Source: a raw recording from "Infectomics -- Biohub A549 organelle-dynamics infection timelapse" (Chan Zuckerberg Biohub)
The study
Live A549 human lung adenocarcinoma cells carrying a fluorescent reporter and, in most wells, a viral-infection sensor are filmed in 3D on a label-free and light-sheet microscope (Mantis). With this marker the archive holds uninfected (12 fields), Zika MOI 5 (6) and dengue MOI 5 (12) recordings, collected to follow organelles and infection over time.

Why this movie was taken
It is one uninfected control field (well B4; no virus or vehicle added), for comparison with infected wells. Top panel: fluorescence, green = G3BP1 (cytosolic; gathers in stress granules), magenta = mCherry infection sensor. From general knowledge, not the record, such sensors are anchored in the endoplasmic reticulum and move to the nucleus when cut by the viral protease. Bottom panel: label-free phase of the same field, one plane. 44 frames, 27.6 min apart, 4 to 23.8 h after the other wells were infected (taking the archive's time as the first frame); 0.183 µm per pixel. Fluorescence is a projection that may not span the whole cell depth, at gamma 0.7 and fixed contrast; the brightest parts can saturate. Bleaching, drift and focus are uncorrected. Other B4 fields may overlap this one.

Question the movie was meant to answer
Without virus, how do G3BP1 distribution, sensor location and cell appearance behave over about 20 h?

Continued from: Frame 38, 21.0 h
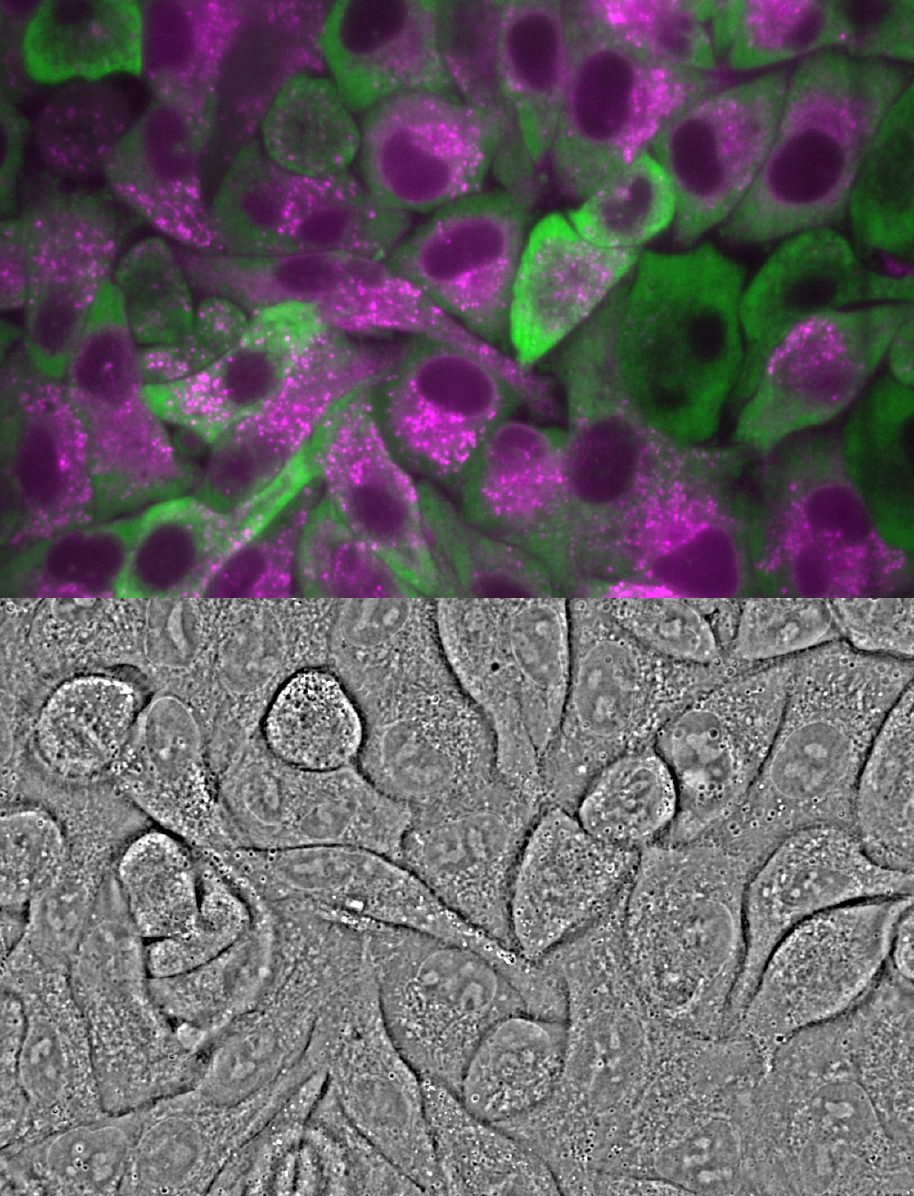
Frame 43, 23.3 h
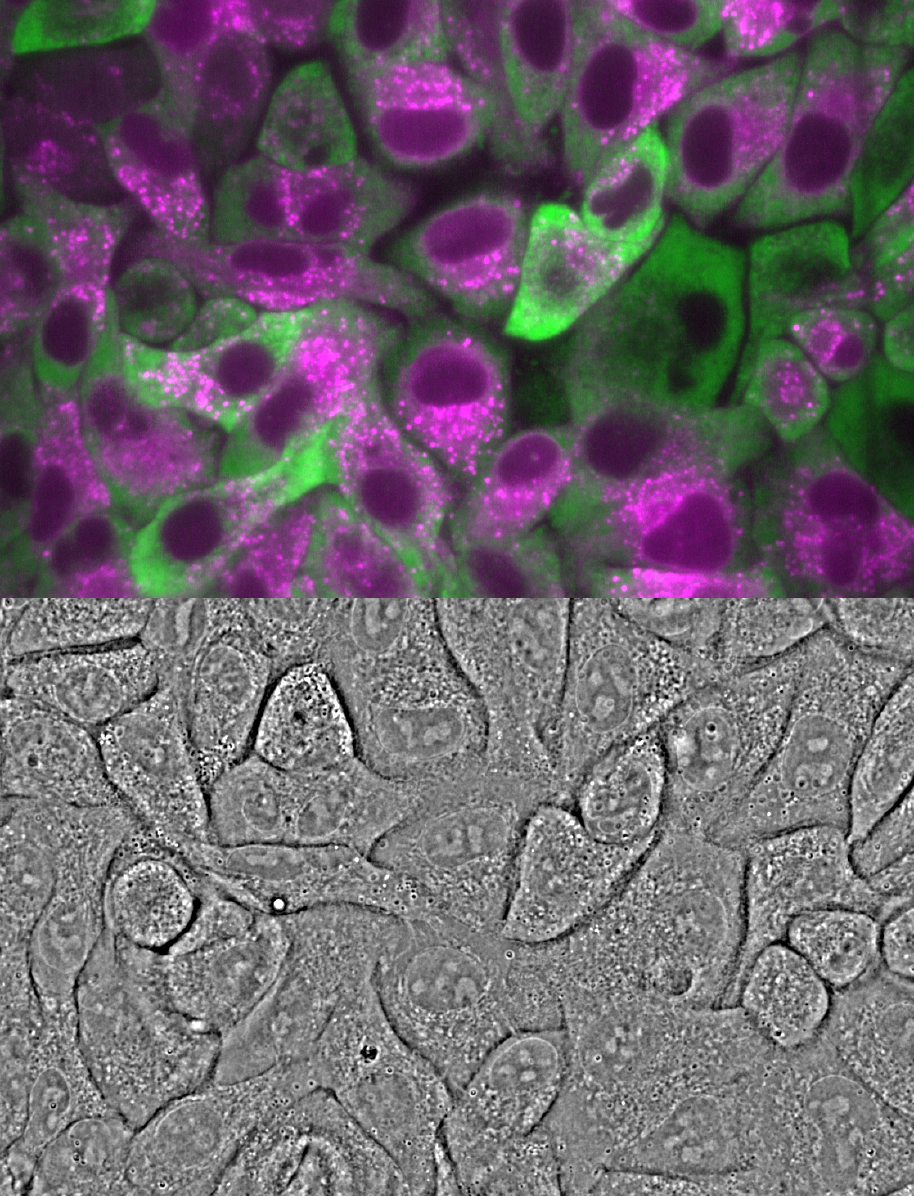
The sheet is still cycling, and three more cells divide without virus. The upper-left cell confirms its metaphase plate: by 21.5 h it is two daughters, which flatten and by 23.3 h show nucleoli in phase. A dim neighbour near the upper edge was still flat at 21.5 h; by 22.0 h it has contracted around a dark patch free of sensor, probably chromosomes, and by 22.4 h two rounded daughters lie beside the round granular cell, the lower one flattening by 22.9 h. The sensor-rich cell near the right edge was still spread at 21.5 h, rounded by 22.0 h and was two daughters by 22.4 h. Both remain round at 23.3 h, so respreading varies between pairs. The upper one already has a compact nucleus containing diffuse mCherry, consistent with post-mitotic import.

The elongated sensor-rich cell loses its long tail between 22.0 and 22.4 h, probably by adhesion release and actomyosin contraction, and its puncta collect below the nucleus. A cell beneath it gathers scattered puncta into a dense juxtanuclear cluster, probably endolysosomes.

The round granular cell becomes angular and partly spreads, further weakening degeneration. The lower bright G3BP1 cell has not divided, favouring thickness or focus. G3BP1 forms no clear granules; the darker intercellular gaps again look focal, since phase shows a continuous sheet.

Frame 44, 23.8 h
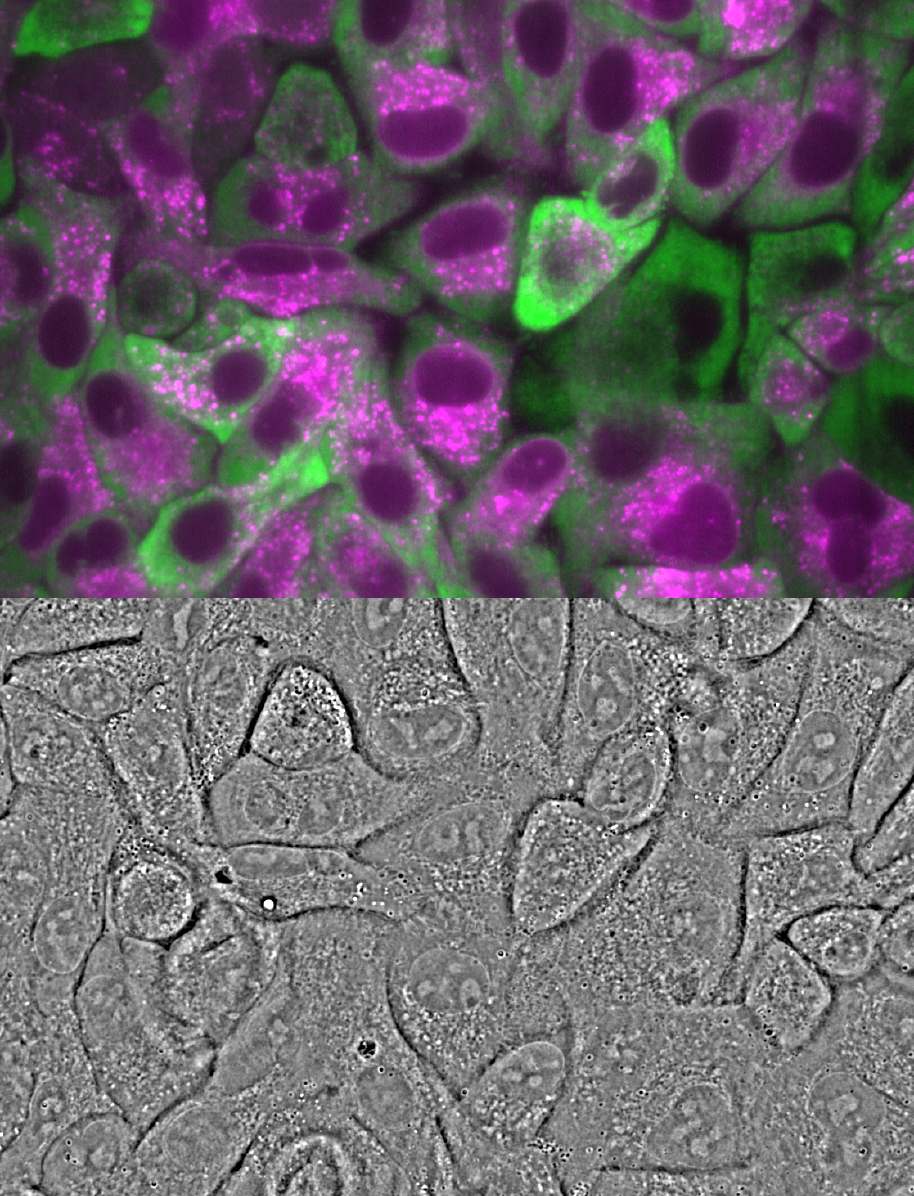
The last sensor-rich pair near the right edge leaves its rounded state, about 1.5 h after division. The lower daughter tapers and the upper one widens as cell-substrate adhesion probably returns, and the upper nucleus fills out while keeping diffuse mCherry. In the central cell and its lower neighbour, sensor puncta pack closer to the nucleus, probably by dynein-driven clustering of endolysosomes, although focus may add to this. The lower bright G3BP1 cell withdraws its pointed tail and extends a corner under its partner, so it is remodelling its adhesions, not dividing. A thin sensor line crosses the elongated cell's nucleus, probably an ER-continuous envelope fold between lobes, though two touching nuclei would look similar.

Over about 20 h without virus, this sheet kept dividing and stayed largely intact, and G3BP1 never formed clear granules. Nuclear mCherry was present in many cells, including new daughters, so an infection call needs a rise above this baseline, not nuclear signal alone.

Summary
This uninfected A549 sheet kept cycling and rearranging for about 20 h. From 4.0 h, interphase cells held G3BP1 diffusely in the cytosol, while the sensor lay largely in juxtanuclear puncta, probably endolysosomes, with some diffuse mCherry in nuclei. About fifteen cells divided, for example near 7.2, 9.1, 11.4, 16.9, 18.7, 19.2, 21.5 and 22.4 h, a few partly hidden by the edge. A dividing cell contracts and loses its nuclear outline, and its condensed chromatin then excludes the sensor. Two round daughters appear within one or two frames. They usually spread over the next 0.5–2 h as nuclei regrow, diffuse mCherry re-enters and puncta gather beside the nucleus. Between divisions, cells extended processes, withdrew tails and filled gaps left by neighbours. Of two very bright G3BP1 cells, the upper probably divided near 18 h, with only one daughter in view; the lower changed shape repeatedly without dividing. No cell formed clear stress granules, and phase showed a largely continuous sheet with prominent nucleoli at 23.8 h.

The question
The movie answers this in large part. G3BP1 is the clearest result: it stays diffuse through interphase, mitosis and migration (4.0, 9.5, 14.6, 18.7 and 23.8 h), although small granules could be missed in projection or saturated cells. Cells stay attached and proliferative, so rounding alone does not indicate infection. Sensor location is a low, steady baseline: the median nuclear level is about 0.6–0.8 of the surrounding cytoplasm throughout, and a second field of this well gives a similar range. Two central cells start much higher, and the lower one's nuclear level falls by about 40% by 8.1 h. In one dengue-infected field of the same plate, by contrast, the ratio climbs from about 0.8 to 3 and clear G3BP1 granules are present by 17 h, so infection shows as nuclear mCherry overtaking the cytoplasm. Focus shifts, uneven background and a few cells per field still prevent a firm threshold.

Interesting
1. Nuclear mCherry may follow mitosis. Chromatin excludes it, then reforming nuclei regain about the parent nucleus's level. The two bright central nuclei at 4.0 h might belong to recent sisters: their birth was not filmed, but they entered mitosis within about half an hour of each other near 18.5 h. Import is moderately likely; its cause is unknown. Track nuclear/cytoplasmic ratio against time since division, with an uncleavable sensor and blots for free mCherry.

2. Daughters rebuild lobed nuclei that smooth at different rates: about two hours in the central pairs (19.2–21.0 h), longer in the teardrop daughters (11.8–14.6 h). Lobing is clear; uneven envelope assembly or missegregation is a guess. Image H2B and lamin, and score lagging chromosomes.

3. The two brightest G3BP1 cells formed no clear granules, and one probably divided, so high G3BP1 did not obviously stop the cycle. Elsewhere, G3BP1 overexpression alone can drive granule assembly (PMC13036192), so these cells may lie below that level, or be compact and thick rather than rich in G3BP1. Confidence is low with two cells. Sort by expression, correct for volume, follow cell cycle and challenge with arsenite.

